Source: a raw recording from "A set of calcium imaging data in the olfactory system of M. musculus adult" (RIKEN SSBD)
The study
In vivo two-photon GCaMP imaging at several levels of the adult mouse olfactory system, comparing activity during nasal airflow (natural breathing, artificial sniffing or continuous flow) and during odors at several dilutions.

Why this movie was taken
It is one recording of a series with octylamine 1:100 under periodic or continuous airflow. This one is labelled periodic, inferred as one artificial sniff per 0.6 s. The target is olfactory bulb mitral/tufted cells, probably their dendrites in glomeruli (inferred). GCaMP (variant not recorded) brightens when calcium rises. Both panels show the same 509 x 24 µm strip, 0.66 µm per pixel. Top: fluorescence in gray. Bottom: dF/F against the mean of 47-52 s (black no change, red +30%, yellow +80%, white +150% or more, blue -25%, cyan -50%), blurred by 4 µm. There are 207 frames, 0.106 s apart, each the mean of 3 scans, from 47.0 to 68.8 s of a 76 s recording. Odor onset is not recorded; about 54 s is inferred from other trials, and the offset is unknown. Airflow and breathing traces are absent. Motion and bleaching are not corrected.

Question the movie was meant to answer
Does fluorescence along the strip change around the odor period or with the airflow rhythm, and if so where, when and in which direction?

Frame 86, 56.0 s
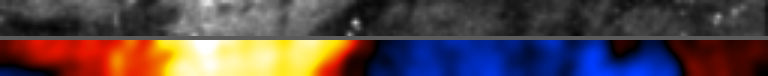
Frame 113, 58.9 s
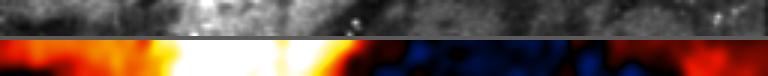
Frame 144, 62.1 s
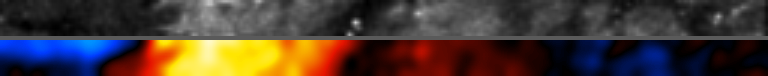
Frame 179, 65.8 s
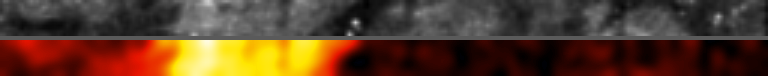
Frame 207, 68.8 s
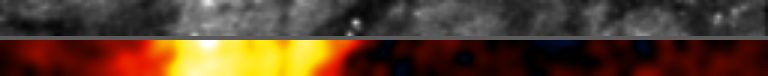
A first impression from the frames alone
The strongest responder shifts by half a sniff from its odor-driven phase and stays highly active after probable offset. Seen: the last odor burst peaks at 60.5-60.6 s, while late peaks fall at 65.6-65.7 s and 68.5-68.6 s. That is about 8.5 and 13.5 sniffs later, so the same dendrites now peak where they used to dip. Activity drops to about 40% above average at 61.3 s, climbs back over about 2-3 s and never returns to baseline. Notes from the companion continuous-flow recording report a steady high level instead. Inference: two drives act on one tuft, a pulsed odor input and a sustained after-drive that each airflow pulse interrupts. Simple washout predicts neither the regrowth nor the phase shift.

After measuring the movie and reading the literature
After odor, a glomerulus pulses at opposite sniff phase
In two of two recordings with artificial sniffs, one smell-driven patch of a mouse olfactory bulb peaked together with each sniff-driven neighbour during the odor, but after the odor response ended it stayed active and peaked half a sniff out of step, in all 11 cycles measured each time; the cause is not known.

The cause of this finding cannot be tested with these files: there is no odor or airflow trace and no receptor-axon recording. Two measurements also went against the simplest form of the first reader's model, and they are given below. The timing change itself is solid.

While octylamine is on, the strongest glomerulus in this strip of mouse olfactory bulb brightens in step with neighbours that respond to airflow. When the odor bursts stop near 60.9 s it falls, though not to rest, climbs back, and keeps oscillating at the sniff rate. It now peaks when those neighbours are lowest: in phase in 8 of 8 odor cycles, antiphase in 11 of 11 cycles afterwards. The repeat recording gives exactly the same counts. All 20 tiles inside the glomerulus flip in each movie, and none of 132 tiles elsewhere does. The airflow clock does not jump. Averaging three scans per frame could not invert one region alone. Both recordings show the same field, so this is one glomerulus, probably in one animal.

In the one continuous-flow recording, the same glomerulus settles after odor on a plateau with no sniff rhythm (amplitude 1.0 against 80 and 73). So the late rhythm needs pulsed air, while the late activity does not.

The first reader proposed a sustained after-drive that each pulse of air interrupts. In favour, the average level is lower with pulsed air than with continuous flow, and the fall occurs within tens of milliseconds of the rise in airflow-driven glomeruli. Against it, peaks stay below the continuous level in 22 of 22 cycles, and the waveform is symmetric, so dips in a plateau cannot be told from late pulses. The swing also grows as the middle glomeruli's bursts shrink, and the fall slightly precedes the rise in two of three reference regions. Inhibition in the bulb is therefore only one possibility.

Octylamine lingering in the nose or tubing, diluted by each pulse and recovering between pulses, needs no circuit. It predicts a lower level in continuous flow, and the reverse is seen, but flow rates are unknown. A weak residual odor arriving late is also possible. The dip and regrowth may be part of a wider post-odor depression, since the left responder also falls and recovers.

The nearest paper opened, PMC6597857, reports suppression of mitral and tufted cells by clean inhaled air. What remains new is the change of phase in one glomerulus between odor and aftermath. I did not find it in print, but the probable source, Iwata and colleagues 2017, could not be read and may plot it. Odor measured at the nostril together with receptor-axon calcium would decide between lingering odor and inhibition.

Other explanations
1. Physical washout and refill, about 30%: octylamine retained in mucus or tubing is diluted by each clean-air pulse and re-accumulates. For: needs no circuit, explains duration. Against: simple washout predicts a lower level in continuous flow and the level is higher, but flow rates are unknown; transduction should make the dip lag. 2. Weak residual odor carried by each sniff and arriving half a cycle late, about 15-20%: for, low concentration lengthens latency (established), the phase shortens from 0.61 to 0.48 as activity regrows, and the symmetric waveform allows it; against, about 300 ms is a large delay. 3. Mitral versus tufted dominance swapping within the glomerulus, about 5-10%: not separable here. 4. Artefact, under 2%: see tried_and_rejected. The trough and regrowth may be a shared post-odor depression: the left responder falls and recovers too (r with responder mean 0.88, 0.91, but only 0.63 in continuous flow); both are slow trends, so this is weak.

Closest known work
Nearest opened: PMC6597857 (passages), two-photon GCaMP6f with artificial inhalation: mitral and tufted cells can show phasic suppression by inhaled clean air alone. Same: airflow-locked suppression. New here: one whole glomerulus changes from in-phase during odor to antiphase afterwards. PMC13066794 (passages): mouse OFF responses anticorrelated with ON, lasting seconds; no sniff-phase inversion in passages read, and here the ON glomerulus itself stays active. PMC5179112 (passages): respiration-triggered inhibition gates sensory-evoked mitral/tufted firing; nearest mechanism, optogenetic single units. PMC8059884 (passages): tonic glutamate and slow return after offset; no inversion in passages read. PMC3761593 (Patterson 2013, odor afterimage): not in the open collection, title only. PMC7378796 (passages): sniff locking. PMC6397952, PMC3578271 (passages): concentration-decrement and OFF cells.

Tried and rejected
Raw-data handling: each frame averages 3 scans (0.106 s, 5.7 samples per sniff), which blurs but cannot invert one region, because neighbours in the same frames keep phase; aliasing would hit all regions. The excerpt hides what follows 68.8 s. Clock jump: rejected. Motion: the first registration was unreliable (offsets of hundreds of pixels); a bounded search on the right half gave 0-1 px, and no difference between peak and trough frames within a movie except 1 px in the continuous one; z-motion not testable. Colour clipping avoided by using gray. Bleed-through: 20 of 20 tiles inside and 0 of 132 outside flip. Dip versus pulse by waveform: no answer. Plateau-ceiling match: came out against. Dips scaling with mid bursts: came out against. Mitral/tufted phase literature: no searches left.

